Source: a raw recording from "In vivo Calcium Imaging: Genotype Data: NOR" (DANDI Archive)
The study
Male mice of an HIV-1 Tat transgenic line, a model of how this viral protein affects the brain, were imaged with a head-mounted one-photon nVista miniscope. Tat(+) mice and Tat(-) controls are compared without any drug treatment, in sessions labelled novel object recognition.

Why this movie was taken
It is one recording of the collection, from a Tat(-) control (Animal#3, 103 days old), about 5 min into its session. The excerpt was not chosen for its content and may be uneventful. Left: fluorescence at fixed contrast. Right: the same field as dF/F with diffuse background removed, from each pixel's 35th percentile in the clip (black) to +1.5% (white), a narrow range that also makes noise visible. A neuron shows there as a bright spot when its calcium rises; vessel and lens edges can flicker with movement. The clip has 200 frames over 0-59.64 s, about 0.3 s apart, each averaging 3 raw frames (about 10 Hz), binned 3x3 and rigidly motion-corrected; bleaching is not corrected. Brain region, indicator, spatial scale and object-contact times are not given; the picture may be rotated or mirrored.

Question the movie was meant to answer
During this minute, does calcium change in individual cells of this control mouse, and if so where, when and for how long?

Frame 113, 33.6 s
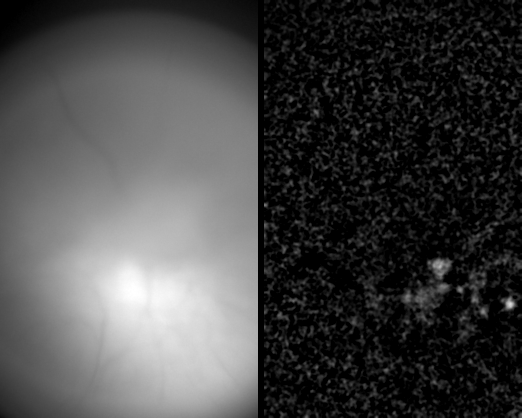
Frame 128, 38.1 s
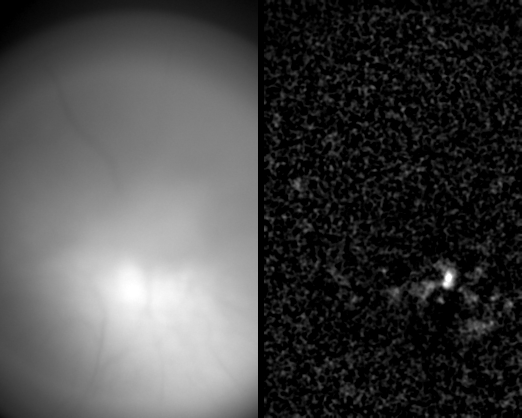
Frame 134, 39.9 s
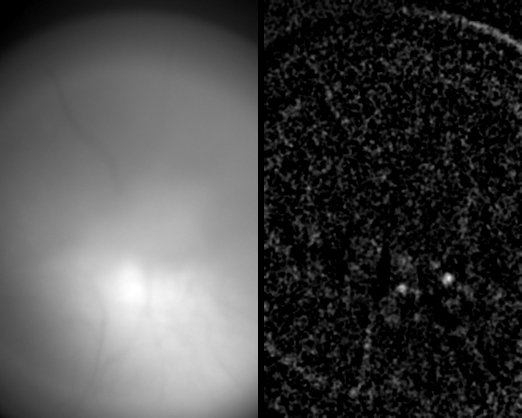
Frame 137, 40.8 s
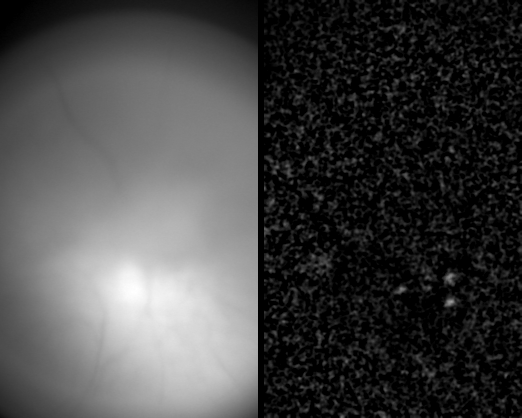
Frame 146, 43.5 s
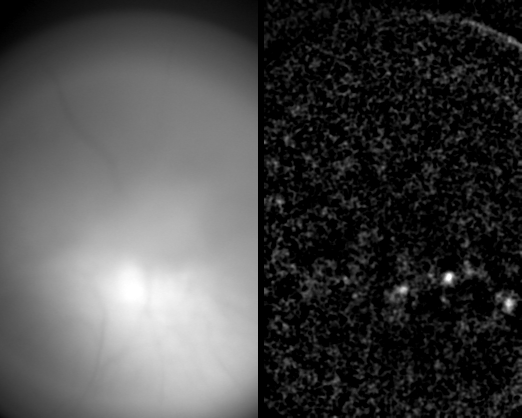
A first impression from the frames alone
A cell silent for 33 s then fires on a near 3.2 s beat, with one beat apparently skipped. The noted peaks are near 33.9, 36.9, 43.8, 46.2, 49.7, 53.0, 55.9 and 59.3 s. The one long gap (36.9 to 43.8 s) is about twice the other intervals. If one beat is missing near 40.3 s, eight cycles span 25.4 s, about 3.2 s each, and every peak lies within roughly 0.4 s of an even grid. The notes reported recurrence but not the skipped-beat pattern. The missing beat falls just after the rim arc and vessel lines brighten at 39.6-39.9 s, so a movement may have interrupted the input or hidden a rise. Slow intrinsic bursting, rhythmic network input or a repeated behaviour are possible (inference). Eight events found after the fact could look regular by chance, because each transient's decay already prevents short intervals. Breathing near the 3.3 Hz averaged frame rate could alias to a slow beat. Averaging three raw frames should suppress this strongly, and it should not affect one spot alone.

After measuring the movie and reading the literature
Quiet cell starts a bout of pulses
In one mouse, one brain cell (of 6 animals looked at) showed no full-sized calcium rise for the first 33 seconds of a one-minute excerpt and then gave eight brief ones, mostly about 3 seconds apart, but the evidence does not establish a regular beat or a skipped one.

Not testable here: whether this cell keeps a beat over its session, and whether it follows behaviour or breathing. Only one minute, averaged to 0.3 s, is available.

The cell itself is real. One spot near the field edge shows no full-sized event for 33 s of the excerpt and then eight brief ones. The raw panel gives the same trace as the dF/F panel (r = 0.98), with peaks of 1.0-1.7% against noise of 0.11%. It does not follow image shift, lens rim or total brightness. The quiet holds for this excerpt only, and slight focal change may contribute to it.

Six of seven intervals are 2.7-3.4 s; one is 6.9 s. The long gap contains no ordinary-sized event. Masking by movement is unlikely, since a similar rim flash at 43.4 s accompanies a visible event.

Whether this is a beat depends on how events are timed. With half-rise times, eight randomly placed events with a dead time are rarely this even: p is 0.0004 at 0.9 s and 0.008 at 2.0 s, or 0.005 and 0.12 after counting the 15 cells with at least six events in six movies. With peak times p is 0.006-0.07 and none survives that count. Adding the small bumps at 51.8 and 57.5 s, or also 38.6 s, removes the regularity (p 0.18-0.73). It is the most regular of 15 cells, and 0 of 12 cells in the five other movies match it.

The skipped beat has no specific support: a pause of random length fits one grid at least as well in 13% of draws, and the real pause is 2.2, not 2.0, mean intervals.

Independence from the network is also open. The mean of 29 other spots does not change around its events, yet 11 of 39 spots are correlated or anticorrelated with it at shift-test p<0.05 (largest r -0.39), possibly through slow trends. Its 0.3 Hz power share is 0.28-0.34, against at most 0.25 in other spots.

The likeliest account (inference) is ordinary bursting with adaptation, in a bout with a pause; repeated behaviour or slow input remain possible. Region and indicator are not given.

Nothing in the record reports it, and no paper on these recordings was found. The nearest work opened, PMC7244196, already shows 0.14-0.60 Hz periodic calcium activity under a miniscope in awake mice; PMC10070758 shows 0.4 Hz rhythms with locked units in awake rats. What remains new is one unlocated example.

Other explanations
1. Repeated behaviour or sensory input driving a tuned cell: about 20%, overlapping the bout account; no behaviour data, untestable. 2. Weak network drive: about 20%; the mean of 29 other spots shows no change around the events (|z| at most 1.3), but 11 of 39 other spots have shift-test p<0.05 with this cell, when about 2 are expected, the largest r being -0.39, +0.31, -0.31. Slow trends (mean population falls after 45 s while this cell is active) may produce these; coupling is not excluded. 3. Clock with one skipped beat: about 4%; random pauses do as well in 13% of draws. 4. Motion, focus or edge artefact making the pulses: about 3%; shifts up to 0.16 px with low correlation. A focal change contributing to earlier quiet is not fully excluded: spot/ring ratio in quiet windows goes 1.0102, 1.0107, 1.0115 and the rim drifts up later; bleaching or lingering calcium could also do this. 5. Movement hid the missing beat: about 3%; a similar rim flash at 43.4 s coincides with a visible event, and 40.4-42.6 s shows no rise. 6. Breathing alias: under 2%; confined to one spot. 7. Two sources mixed in some events: about 10%; extra lobe at 43.7 and 46.1 s.

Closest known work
NEAREST, OPENED (passages): PMC7244196, miniscope calcium imaging in awake mouse accessory olfactory bulb with periodic activity at 0.14-0.60 Hz (mean 0.27); in slices, single mitral cells are silent, irregular or periodic. Same: method, tempo (here 0.31 Hz if periodic). Different: glomerulus-scale rhythm in resting animals over minutes; here one spot, unknown region, eight events. OPENED (passages): PMC10070758, about 0.4 Hz LFP rhythms in awake rat prefrontal cortex and hippocampus with units locked and phase resets at task events. Same: time scale, awake task; different: LFP and units, rats, population rhythm. NOT OPENED (abstracts in search): PMC10781645, entorhinal oscillations of tens of seconds to minutes; PMC12962782 and PMC11427051, bursting cholinergic neurons. What is left as new: only this single unlocated example, with no demonstrated rhythm.

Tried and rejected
Display artefact: rejected, raw panel gives the same trace. Repeated frames: none identical, minimum frame difference 0.50 grey levels. Shift, rim and global brightness as source: rejected. Ordinary-sized hidden event in the gap: none. Same regularity in other movies: not found. My earlier claim of no coupling to neighbours: withdrawn after a check. The neighbours correlated with it at 30-60 s in a check, (509,262) r 0.44 and (463,317) r 0.45, do not rise consistently at its events: about -0.07 to 0.66% and -0.03 to 0.67%. The a check ROI list contains rim and border spots and its ring-contaminated neighbours (for example r -0.67) and is used only after amplitude and distance filters. Deconvolution preferred the shortest kernel tried (0.5 s), so it is not used for timing. PROCESSING AND EXCERPTING: 3-frame averaging (Nyquist about 1.7 Hz) cannot by itself make local 1-s pulses but limits event timing to about 0.3 s, which alone moves the concentration from 0.934 to 0.851. The 35th-percentile baseline affects the right panel only. Excerpting matters: quiet before 33 s holds only within this clip, and the bout is cut off by its end.

